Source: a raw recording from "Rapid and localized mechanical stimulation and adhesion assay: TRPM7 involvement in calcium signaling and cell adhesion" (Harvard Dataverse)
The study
The authors briefly vibrate the soft gel beside human umbilical vein endothelial cells (HUVECs) with a glass probe and follow intracellular calcium. One series varies the gel coating (full fibronectin, low fibronectin, none); another compares TRPM7 siRNA with non-targeting siRNA.

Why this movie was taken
It is one of many single-field recordings, here from the low-fibronectin group (5% of the normal amount, no crosslinker, no siRNA; condition read from the file name). Gel about 20 kPa, 37 °C, 40x widefield. Left: DIC. Right: same field, YPet/ECFP ratio of the Cameleon calcium sensor (higher = more calcium), log scale: blue ≤1.5, cyan 2.0, green 2.7, yellow 3.7, red ≥5. Brightness follows sensor fluorescence; colour in dim areas is unreliable. 17 uneven frames at 0, 30, 60, 90, 120, 196, 201, 211, 221, 231, 241, 251, 261, 291, 321, 351, 381 s. The stimulus (about 207 Hz) fell in the imaging pause between frames 5 and 6; it was not filmed and the probe position was not logged. Fluorescence smoothed and background-subtracted, with no bleach or drift correction. Pixel size not recorded (about 0.4 µm, inferred).

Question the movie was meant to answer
Does the calcium ratio differ before and after the vibration on this coating, and if so where and for how long?

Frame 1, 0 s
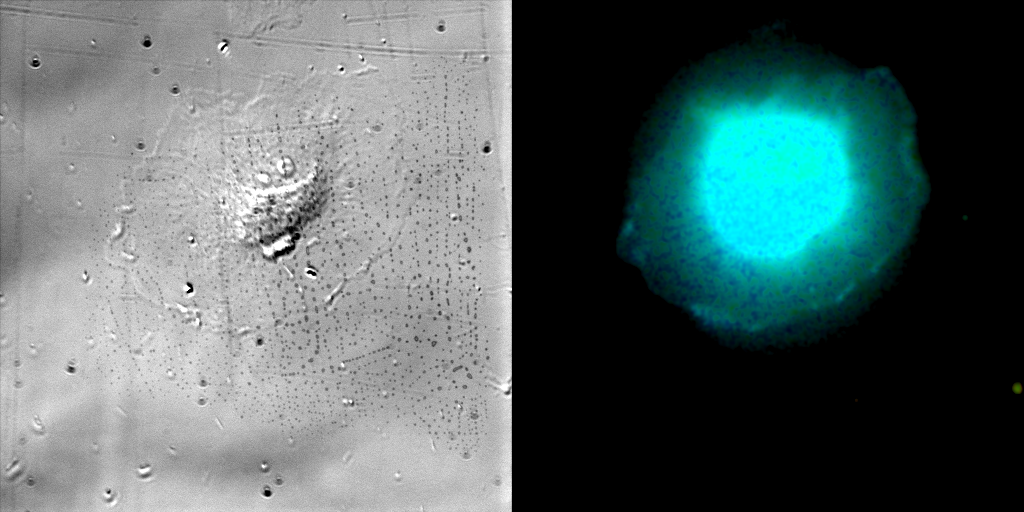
A single endothelial cell, from the lining of the human umbilical vein, sits alone on a soft gel carrying little fibronectin. Integrins bind that fibronectin and link it to actin, so gel movement can pull on the cell's cortex and membrane. At rest, pumps in the plasma membrane and ER keep cytosolic calcium near 100 nM against a roughly ten-thousand-fold gradient. In other work, stretch opens calcium-permeable channels, with TRPM7 the candidate in this study, and IP3-driven ER release can amplify the entry. The experiment asks whether vibration still raises calcium when there are few adhesion sites to transmit it.

Now, before any stimulus, the cell looks spread and at rest. It has flattened into a thin, roughly round lamella around a thick, granular centre that probably holds the nucleus and most organelles. Short ridges along the margin, brighter in the sensor image too, are probably ruffles or folds, so sparse fibronectin has not prevented spreading. Cameleon reads close to 2.0 across the centre, with no hot spot or wave, which fits a quiet baseline. The centre outshines the lamella because its greater depth holds more sensor, not more calcium; the mottled, dim periphery is too weak to show real local differences.

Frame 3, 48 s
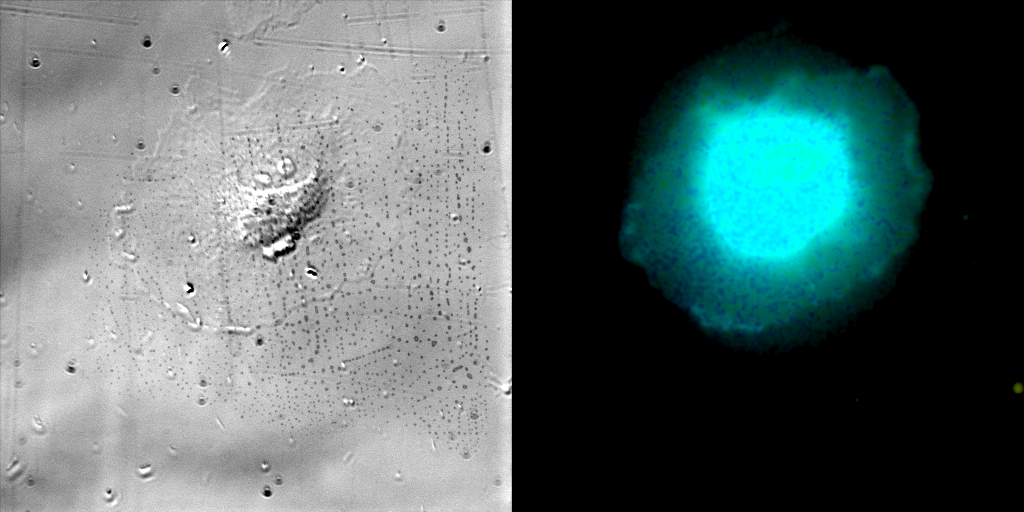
The endothelial cell holds its calcium steady while its margin keeps remodelling. By the recording's frame list this third frame is at 60 s, still before the vibration. Cameleon stays near 2.0 across the centre, so pumping and leak appear balanced and the baseline is usable. A very slight, stable rise overlies rounded bodies in DIC that are probably nucleoli; it may reflect how the sensor behaves in the nucleus rather than extra calcium.

The lamella's edge is livelier: ridges along one stretch of margin fade, while those on a neighbouring stretch join into a longer arc, and the cell's overall footprint barely changes. This turnover supports the earlier reading of them as ruffles. Branched actin probably pushes the edge up and back; in other cells, protrusions that fail to anchor often fold this way, so sparse fibronectin may contribute. This ruffling proceeds without any resolved calcium rise, although sampling every 30 s could miss brief flickers.

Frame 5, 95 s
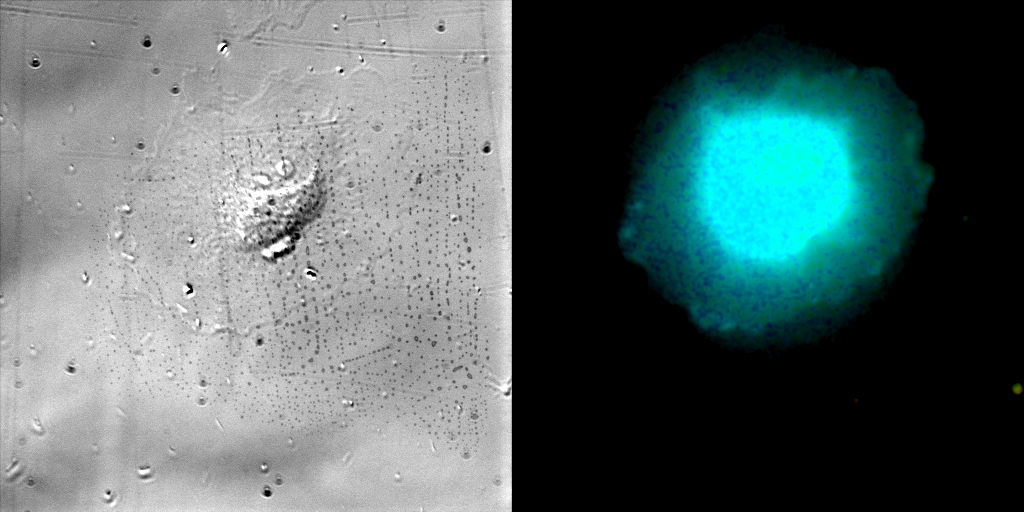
The endothelial cell reaches the end of its baseline with calcium still balanced: by the recording's frame list this is the fifth frame, at 120 s, the last before the vibration. Cameleon stays near 2.0 across the centre, and the faint, steady elevation over the probable nucleus neither grows nor spreads, which suits a fixed property of the sensor or compartment better than calcium release. Any clear rise after the pause will therefore stand out against two minutes of quiet, though not against flickers shorter than the sampling interval.

The margin meanwhile takes its ruffle apart. The long arc seen earlier first shortens, then breaks into small, low ridges, while the cell's footprint barely changes. A fold lasting only a minute or so probably flattens as its branched actin disassembles and membrane settles back into the lamella. The cell appears to recycle its edge without net spreading or retraction, so its adhesions, though probably few, still hold.

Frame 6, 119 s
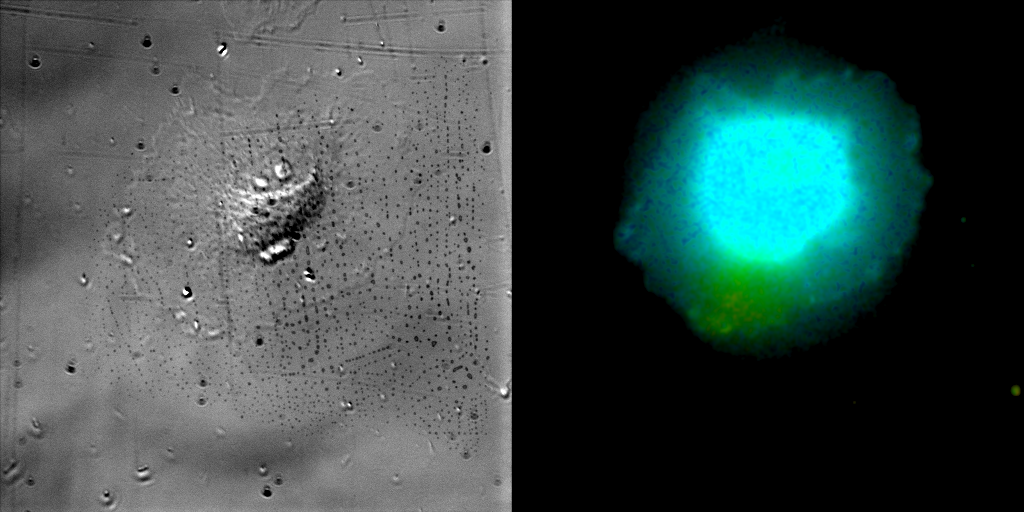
The endothelial cell now holds a local calcium rise. By the recording's frame list this is the sixth frame, at 196 s, the first after the unfilmed vibration. Cameleon climbs from about 1.95 to 2.5-2.8 across one sector of the lamella, reaching from the thick centre to the margin. The rise is strongest in the middle of the sector, roughly 15 µm inside the edge, and a little weaker at the margin itself. The rest of the cell stays within a few percent of baseline. Dim areas give noisy ratios, but a coherent patch this strong is real.

Calcium probably entered through stretch-sensitive channels there, perhaps TRPM7, while buffers and pumps limit its spread; local ER release would also fit. So sparse fibronectin may still transmit enough force. Onset is unseen, and one cell alone could be active by chance, but in sister recordings of this series the first frame after vibration shows a rise on this same side of the field, which suggests the side where the probe was usually set.

The margin bordering this sector loses its fine ridge, leaving short folds, without obvious retraction. Ruffles were already turning over, so calcium need not be the cause.

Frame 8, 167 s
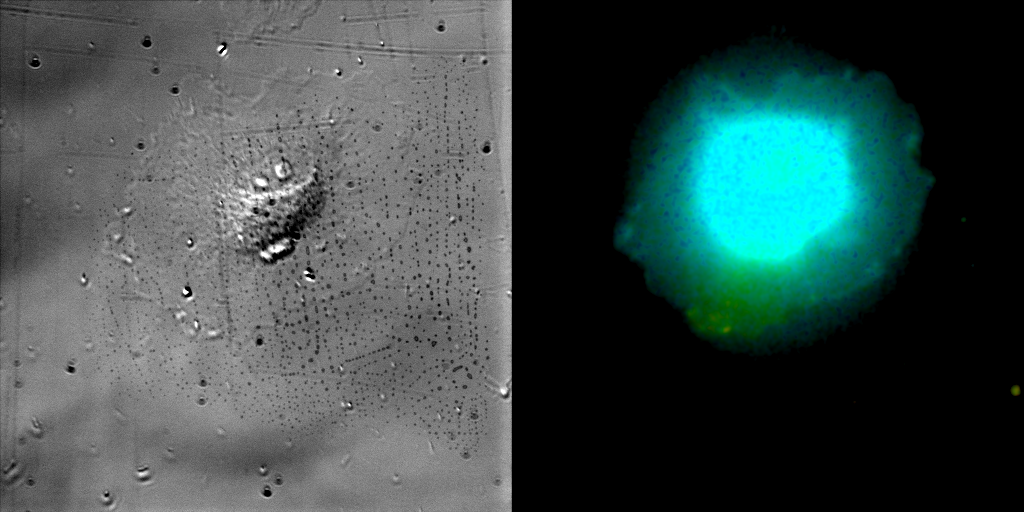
The endothelial cell keeps feeding its local calcium rise near the margin for a few seconds, then starts to clear it; by the frame list this is 196 to 211 s. By 201 s Cameleon within about 10 µm of the edge climbs from about 2.6 to 2.9, with patches near 3.5, while the middle of the sector barely changes. The peak therefore moves about 10 µm outward. The centre, where it borders the sector, rises very slightly. By 211 s the margin and the inner part have fallen together, to about 2.6 and 2.4, leaving the highest readings in small spots by the edge.

Diffusion could carry calcium outward from the middle of the lamella, but spreading alone should not lift the margin above the earlier maximum. A source near the edge was probably still active, such as open channels or local ER release, although a lagging sensor could mimic part of the climb. Some calcium probably also diffused inward, where the thick centre diluted it. The even fall afterwards suits pumps working throughout the sector, with the source weakening. The cell's outline holds steady, so this signal brings no visible contraction. Fine spots in this dim lamella may be ratio noise.

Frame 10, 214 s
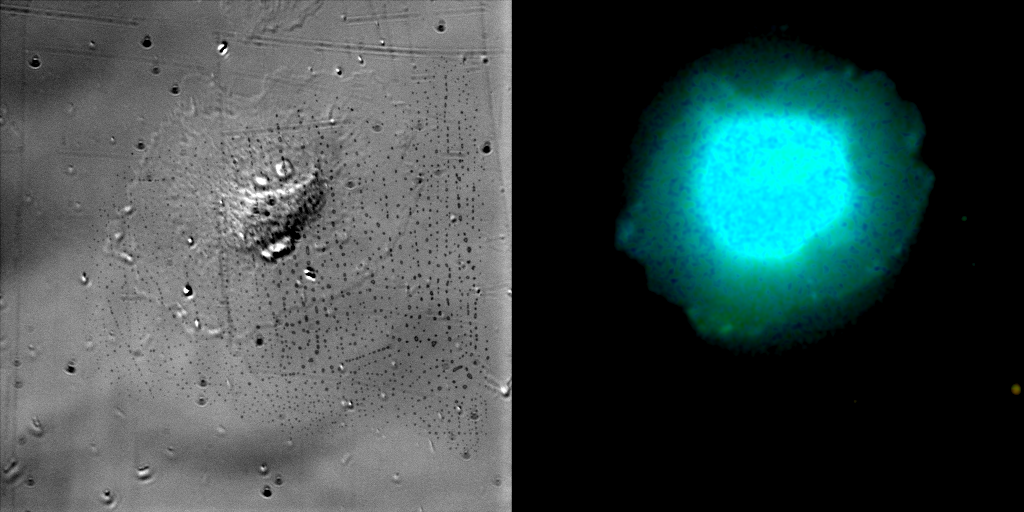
The endothelial cell clears most of its local calcium rise within about twenty seconds; by the frame list this is 211 to 231 s. Cameleon in the sector falls fastest over the first ten seconds. By 231 s its inner part nearly matches the neighbouring lamella, leaving only a weak elevation beside the margin. Entry or release has probably slowed enough for plasma-membrane and ER pumps to overtake it, while diffusion dilutes the remainder. The residue lies where readings peaked, so a small leak may persist there, although slower local removal could look the same.

The centre shows no rise and perhaps drifts slightly lower, so no regenerative wave, such as IP3-driven release can sustain, is visible. Slight shifts elsewhere in the dim lamella are too uncertain to call spread.

The far margin, opposite the sector, shows clearer ridges while the footprint holds. Ruffling probably continues there independently of this calcium signal.

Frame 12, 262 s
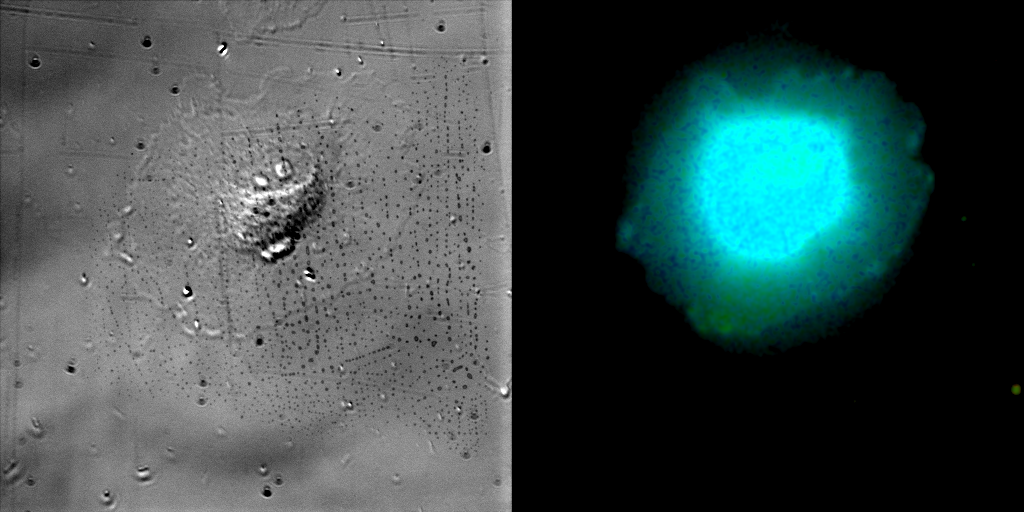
The endothelial cell stops clearing and holds a small calcium residue at the sector's margin; by the frame list this is 231 to 251 s, nearly a minute after the first post-vibration frame. Cameleon there stays modestly above the neighbouring lamella through both new frames. The elevation looks slightly broader at the end, but no more than the noise of this dim region allows. A free calcium deposit would probably have kept fading over these seconds, so a weak leak through channels or ER may now nearly balance the pumps. Slow unloading of local buffers could look similar. The centre stays near 2.0, so the signal remains confined.

Folds sharpen along the margin opposite the sector, where short ridges join into a longer wavy one, and fine ridges reappear beside the sector too. Actin-driven ruffling therefore probably continues around much of the edge, whether or not calcium is raised there. The footprint holds, with no contraction evident.

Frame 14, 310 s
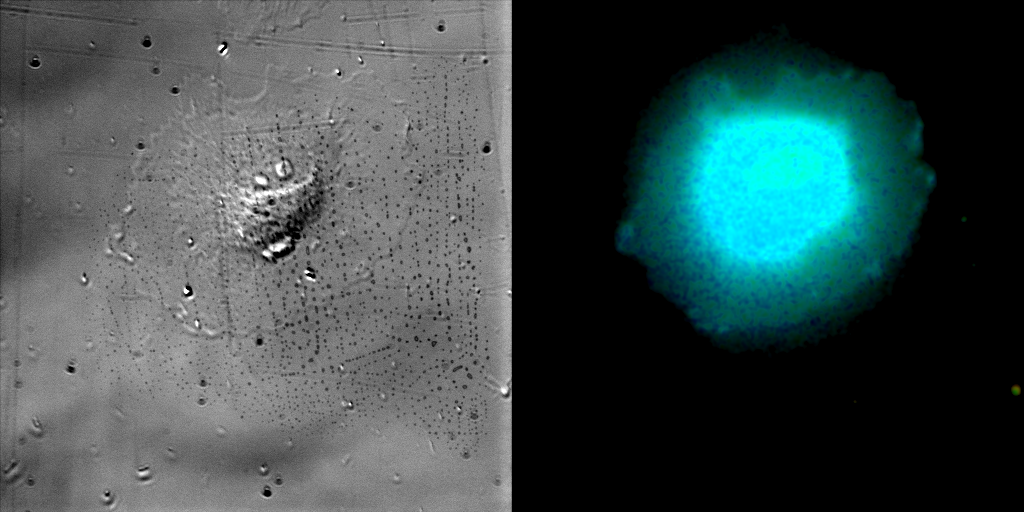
The endothelial cell finishes clearing its local calcium rise; by the frame list this is 251 to 291 s. The residue at the sector's margin weakens over the first ten seconds and is no longer distinct by the last frame, so the clear part of the rise ended 65 to 95 s after it was first seen. The plateau noted earlier was therefore brief: any leak there has probably closed or been outpaced by the pumps.

Cameleon in the former sector settles at about 1.95, the level it held before the vibration. It reads slightly below much of the lamella, but it did so at baseline too, so this is probably a standing property of a thin, dim region. Nothing here shows plasma-membrane pumps driving calcium below rest. The centre stays near 2.0, and its faint elevation over the probable nucleus persists, outlasting the transient as a fixed sensor property would.

Folds beside the sector join into a more continuous arc, and a new sharp ridge stands up on another stretch of margin. The footprint holds, so the cell recovers without visible contraction or detachment.

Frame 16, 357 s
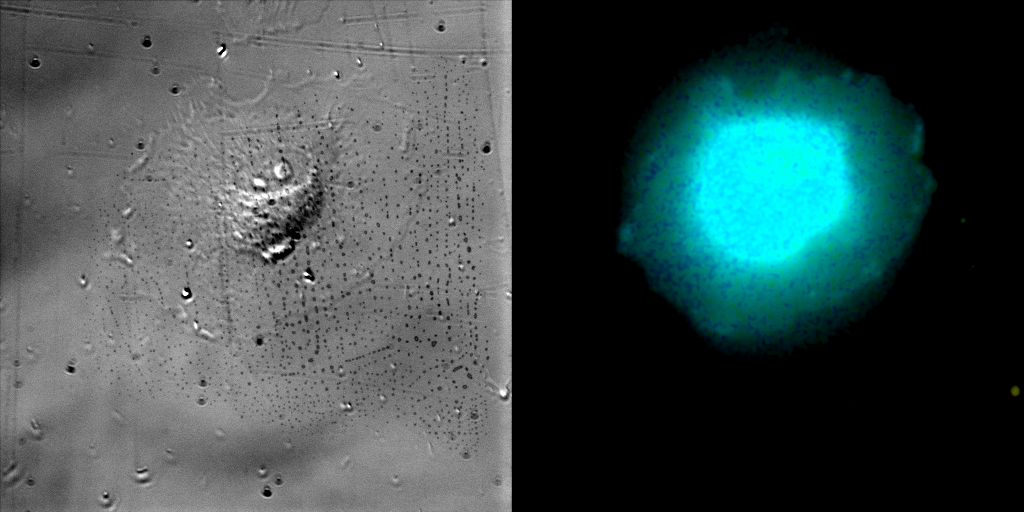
The endothelial cell keeps calcium near rest and shows no second transient; by the frame list this is 291 to 351 s. At 321 s Cameleon beside the former sector's margin reads about 2.05, roughly 5% above its pre-vibration level, and by 351 s it has eased to about 2.0. Other parts of the lamella stay within about 2% of baseline. This may be a small leak or slow unloading of buffers in the region that responded.

However, the part of the centre nearest the sector also edges up by two to three percent between 291 and 321 s. A slight shift in sensor or background across the whole cell could therefore explain much of it, so the late elevation is uncertain. The probable nucleus still reads about 2% above its surroundings, as a fixed sensor property would, although the rise around it makes this harder to see.

Marginal folds keep turning over: the arc beside the sector fades, then a short fold stands up there again, while others sharpen elsewhere along the edge. The footprint holds, so ruffling has outlasted the clear calcium signal.

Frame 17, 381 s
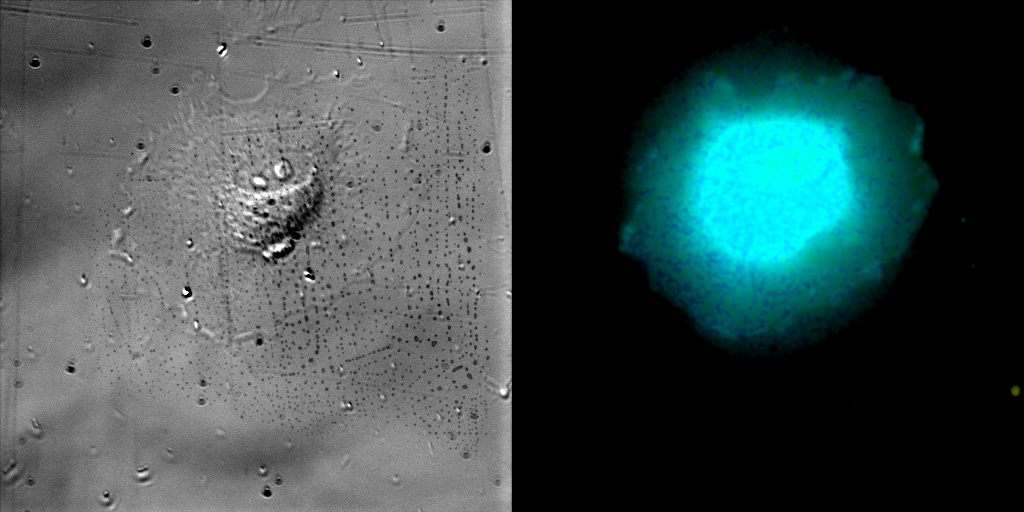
The endothelial cell ends the recording back at its resting calcium balance; by the frame list this is 351 to 381 s. Cameleon stays close to 2.0 across the centre, the former sector reads its pre-vibration level of about 1.95, and no patch rises above the noise of the dim lamella. The slight elevation of the previous minute therefore did not build into a second transient. The faint elevation over the probable nucleus remains.

The margin still remodels: a new fold stands up along the edge of the former sector, while most other folds shift only a little. Actin turnover probably continues at ordinary calcium, with the footprint intact.

Overall, this cell shows one local rise, first seen after the vibration and mostly cleared within about 95 s. Its restriction to one side resembles the local responses that HUVECs gave to gel vibration in earlier work with a similar device, where most responses spread through the cell (PMC3203865). Mechanically triggered entry is therefore the likeliest reading on sparse fibronectin, but one cell with an unfilmed stimulus cannot exclude coincidence or identify the channel.

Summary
A spread endothelial cell keeps cytosolic calcium low by balancing leak against plasma-membrane and ER pumps. Its integrins can pass gel movement to cortex and membrane, where, in other work, stretch opens calcium channels. From 0 to 120 s this cell rested, with Cameleon near 2.0 across the centre and about 1.95 in the part that later responded. At 196 s, the first frame after the unfilmed vibration, calcium was raised in one sector of the lamella, to about 2.8 in its middle and 2.5 at its margin. By 201 s the peak had moved outward, to about 2.9 with patches near 3.5 close to the edge. The whole sector then fell from 211 s. About three quarters of the peak rise had gone by 231 s; a small marginal residue lasted to about 251 s, weakened at 261 s and was no longer distinct at 291 s, when the sector read its own baseline. A doubtful elevation of about 5% at 321 s faded by 381 s. The centre stayed near 2.0 throughout. Marginal ruffles, probably actin-driven, kept turning over, without visible contraction, detachment or net spreading.

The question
Largely answered for this cell. Calcium does differ after the vibration: the five baseline frames (0–120 s) lack the rise seen in one lamellar sector from 196 s, strongest mid-sector at first and near the margin at 201 s. The residue shows at 221–261 s and is not distinct at 291 s, so the clear signal ended 65–95 s after it was first seen. Its true duration is unknown, because onset lies in the pause between 120 and 196 s. The centre barely responds, and no second transient follows. A mechanical trigger is likely: two other 5%-fibronectin recordings and one fully coated recording also show a rise on this same side of the field in the first frame after vibration, although another 5% cell barely responded and one uncoated cell showed none. The probe position is still unlogged, and so few cells cannot rank the coatings or test TRPM7.

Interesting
First, the rise stayed in one sector while its peak moved outward and the margin exceeded the earlier maximum, suggesting a lasting source near the edge without a regenerative wave. Confinement is fairly certain; the source is not. In HUVECs on vibrated gels, removing external calcium abolished most responses, while emptying the ER or blocking phospholipase C left mainly local ones (PMC3203865). This cell may thus have had entry without ER amplification; fast imaging with calcium-free medium, or an IP3-receptor blocker, would test that.

Second, clearing came in two steps: a fast fall over about 20–30 s, then a marginal residue that held for about 20 s before disappearing. A small continuing leak or slow buffer unloading could both do this, and the region is dim. Withdrawing external calcium during the plateau would separate them.

Third, folds formed and disappeared before, during and after the transient, so ruffling probably does not need a calcium rise visible at this sampling, although store-operated entry supports ruffling in U2OS cells (PMC5428229). Sparse adhesion may favour folding. Turnover is clear, its cause uncertain. Imaging actin and calcium together on both fibronectin levels, with Arp2/3 inhibition and calcium buffering, would test both ideas.

